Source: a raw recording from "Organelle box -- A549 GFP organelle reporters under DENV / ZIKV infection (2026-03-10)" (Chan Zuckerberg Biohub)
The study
Live A549 human lung adenocarcinoma cells, each well carrying one GFP-tagged organelle marker, were imaged in 3D every 6 hours under four conditions: two uninfected replicate wells, Dengue virus and Zika virus. The collection allows organelles to be compared between infected and uninfected wells.

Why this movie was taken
It is one of 16 fields from the Dengue well (C2) with this marker, and was not chosen for what it shows. Left panel: GFP-tagged H2BC21, a chromatin marker, in grey. Right panel: label-free phase of the same field, one plane, reconstructed from brightfield. Scale 0.353 µm per pixel. There are only 3 frames, at 0, 6 and 12 h after the first; later frames had no cells in focus and were cut. Filming began a few hours after virus was added; the exact delay and dose are not given. No channel reports which cells are infected. GFP is a maximum projection that may not span the cells' whole depth, shown with gamma 0.7 and fixed contrast, so the brightest parts can saturate. Bleaching, drift and focus are uncorrected. Cells can move, divide or detach unseen between frames.

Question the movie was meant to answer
Do the number, shape, position or chromatin pattern of the nuclei, or the look of the cells in phase, change over 12 h in a Dengue-exposed well, and if so, how?

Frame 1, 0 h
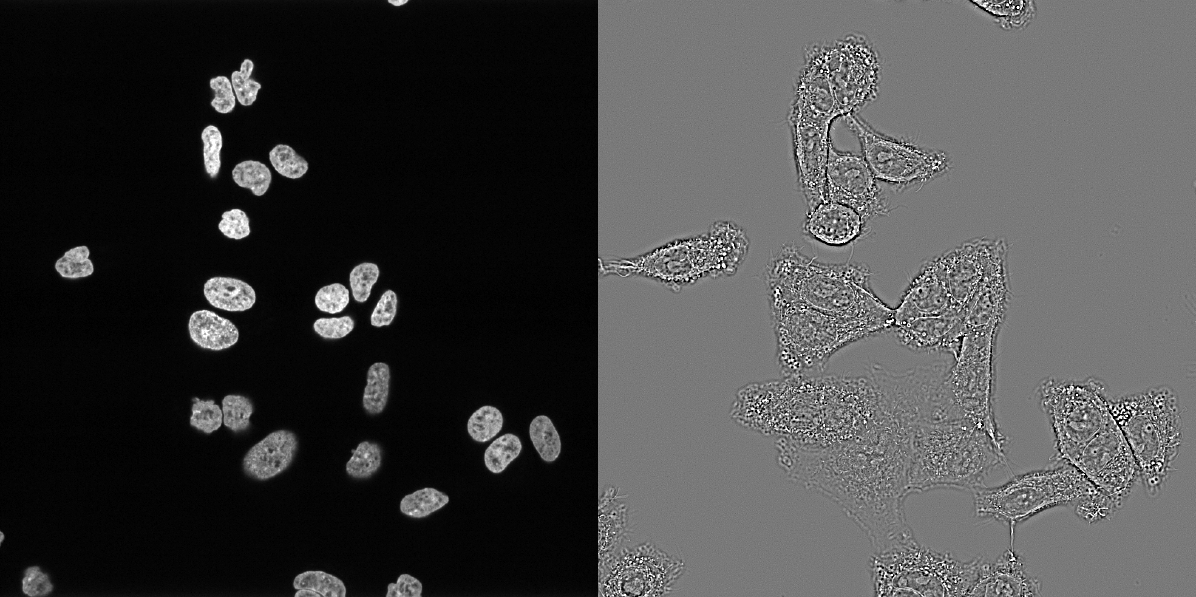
These are A549 lung epithelial cells growing in small islands. H2BC21-GFP is built into nucleosomes, so it shows how DNA is packed: denser signal marks compacted chromatin, and the dark holes are mostly nucleoli, which contain little chromatin. In cycling cells this pattern should give way to condensed chromosomes for about an hour at mitosis, so 6-hour sampling will catch few divisions in the act.

Dengue is an RNA virus that replicates on remodelled ER membranes in the cytoplasm. In other work, however, its NS5 and capsid proteins also enter the nucleus, and capsid can bind histones. The experiment asks whether exposure alters nuclei or cell shape, though nothing here identifies infected cells.

A few hours after virus was added, the population looks largely intact and in interphase. About 25 nuclei have textured chromatin with clear nucleolar gaps, and none shows a metaphase plate or the dense fragments of apoptosis. Most cells are spread and touching neighbours, some as very thin sheets; one in the upper island is rounded, but its chromatin is not condensed into chromosomes, so it may be loosely attached or recently divided. Several nuclei are lobed or notched, which is common in this cancer line and cannot be credited to virus. Close pairs may be sister cells.

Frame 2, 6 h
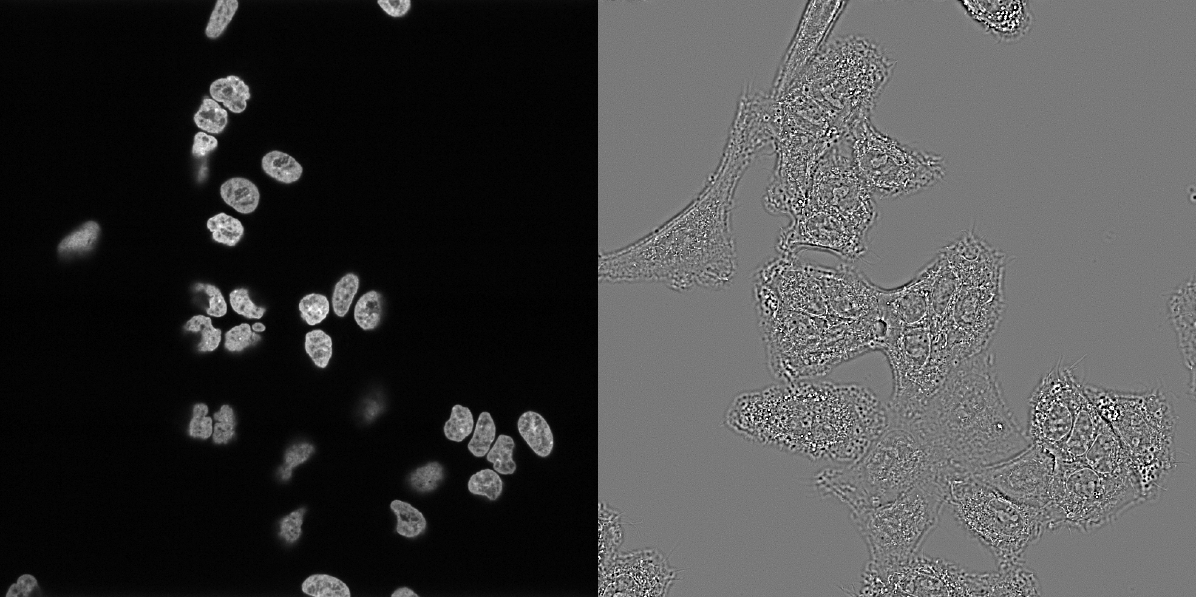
The cells kept cycling after virus exposure. In the central island, two large oval nuclei (about 200 µm² each at 0 h, with roughly twice the histone signal of most others, as G2 cells should have) have been replaced by four smaller ones, so both cells probably divided unseen. Several daughter nuclei are crescent-shaped or notched, as nuclei reforming in early G1 can be, though incomplete depth coverage may exaggerate the gaps. A chromatin body about 4 µm long beside one is probably a micronucleus from a missegregated chromosome, common in cancer lines and not evidence of infection.

In the right-hand island the two inner nuclei have likewise become a row of four beside an unchanged outer neighbour, with new borders in phase. Both inner cells probably divided too, though an arrival is possible. Among the thin cells, two small dim nuclei lie where one very large nucleus was; that may be another division, or a neighbour moving in while part of the large nucleus lies out of focus.

The rounded cell has flattened into its neighbours, so it was viable, and the isolated cell on the left has spread and extended toward the upper island. One earlier close pair still seems to share a cell body, suggesting a binucleate cell. Dim nuclei in thin cells look defocused rather than decondensed. No apoptotic fragmentation is evident.

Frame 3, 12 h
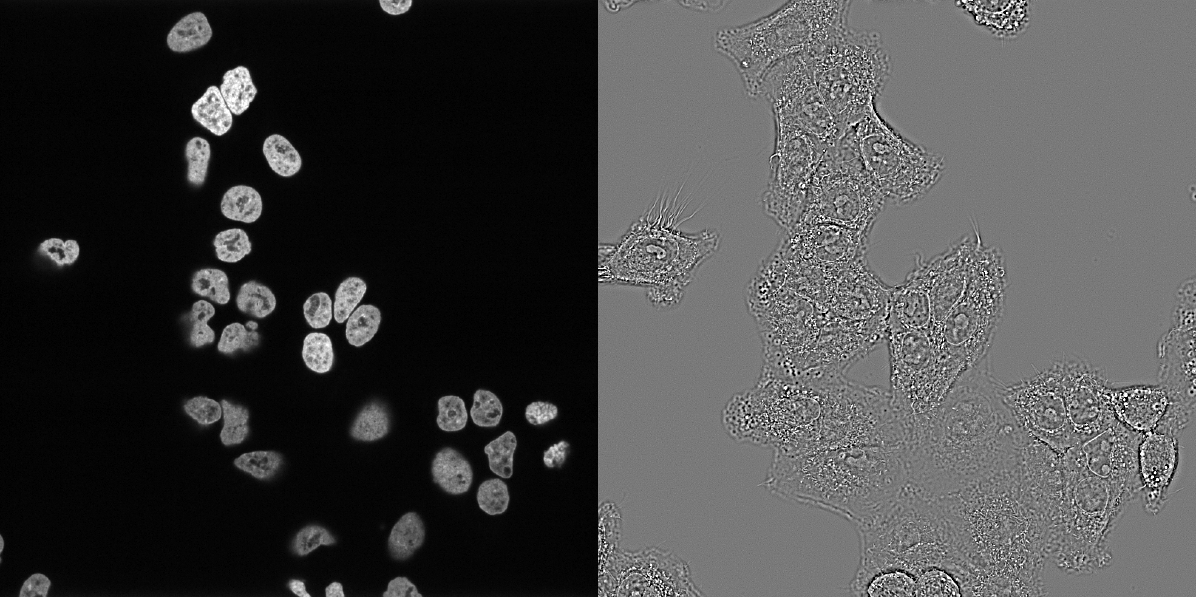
The cells are still dividing 12 h into filming. At the outer edge of the right-hand island, one large oval nucleus (about 160 µm²) has given way to two of about 75 to 90 µm² with clumpy chromatin, in compact cells that have not yet flattened: probably daughters just out of mitosis, still decondensing. At the bottom edge, two rounded cells with bright nuclei lie side by side where a large flat nucleus was. They are probably daughters too, but the field edge cuts them and two nuclei lay nested there at 0 h, so their parentage is less certain.

Other cells appear to be growing toward division. The two uppermost nuclei of the upper island have enlarged, and their summed histone signal has doubled while their neighbours' rose about 1.4-fold. That fits passage through S phase, though focus also affects the signal.

In the central island, the upper two daughters have fuller nuclei with clearer nucleolar gaps, as expected when nuclei expand and nucleoli reform in G1; the lower two remain notched and partly blurred. The small chromatin body persists, supporting a micronucleus.

The left-hand cell has pulled away from the upper island, leaving thin retraction fibres, while the spindly cell at the top has spread. No nuclei show apoptotic fragmentation. These changes fit ordinary growth and migration; without an infection marker they cannot show a Dengue effect, or exclude one.

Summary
H2BC21-GFP is incorporated into nucleosomes, so it reports DNA packing, nuclear shape and nucleolar gaps in these A549 cells. At 0 h the cells form small islands of interphase nuclei. By 6 h, two large nuclei in the central island have become four smaller, notched ones with a small chromatin body beside them, and two inner nuclei of the right-hand island have become a row of four; all four cells probably divided. The rounded cell of the upper island has flattened. By 12 h, two more pairs of bright nuclei sit in compact or rounded cells, at the edge of the right-hand island and at the bottom, probably after recent mitoses. Two of the four central daughters have filled out; the other two stay notched. Mitosis itself was never caught, as 6-hour sampling predicts. Over 12 h the top pair of the upper island enlarged and doubled its histone signal, while its neighbours' stayed level, suggesting S phase. The upper and central islands met by 12 h, and the left-hand cell extended toward the upper island, then retracted. Visible nuclei rose from about 28 to 32 to 35, including edge nuclei and some arrivals. No apoptotic fragmentation appeared.

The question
Partly. Nuclei and cells do change. Nuclear number rises, mostly through probable divisions (0 to 6 h in the central and right-hand islands, 6 to 12 h at the right and bottom). Daughter nuclei start small, notched or clumpy, and some round out by 12 h. Cells spread, move and join islands. Apart from post-mitotic and growing nuclei, chromatin shows no consistent, population-wide shift, though defocus and incomplete depth limit that judgement. Two uninfected fields of the same series also gain nuclei over 12 h (about 1.4- to 1.5-fold by automated count, against about 1.25-fold here) and contain notched nuclei and small chromatin bodies, so none of these features is specific to the Dengue well. Whether Dengue caused any change is not answered: there is no infection marker, and a few fields cannot test a difference in rate. The cells may be uninfected, or infected too recently to show effects.

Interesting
1. Neighbours divided together: both large central cells, and probably both inner cells of the right-hand island, divided between 0 and 6 h, while the neighbouring four-nucleus cluster kept its count throughout. They may be sisters; related cells have correlated cycle durations in other work (PMC7018508). The central divisions are fairly certain, the right-hand ones probable, kinship a guess. Lineage tracking at 10-minute intervals with a FUCCI reporter would test it.

2. A small chromatin body persists beside one daughter from 6 to 12 h, probably a micronucleus, though a bleb joined to the nucleus is possible. A similar body stays beside a nucleus in an uninfected field, so virus is not needed to make one. In other work Dengue protease cleaves cGAS (PMC10011430), but micronuclei proved weak activators of cGAS–STING (PMC10837050), so any interaction is speculative. Lamin B1, cGAS and viral NS3 staining, with micronucleus counts in uninfected wells, would test it.

3. Two closely apposed nuclei below the central island share what looks like one cell body at 0 and 6 h and stay paired at 12 h, when the cytoplasm around each looks different in phase. Failed cytokinesis or fusion is possible, but two tightly joined cells are not excluded. Membrane labelling would decide, and earlier filming would show the pair's origin.

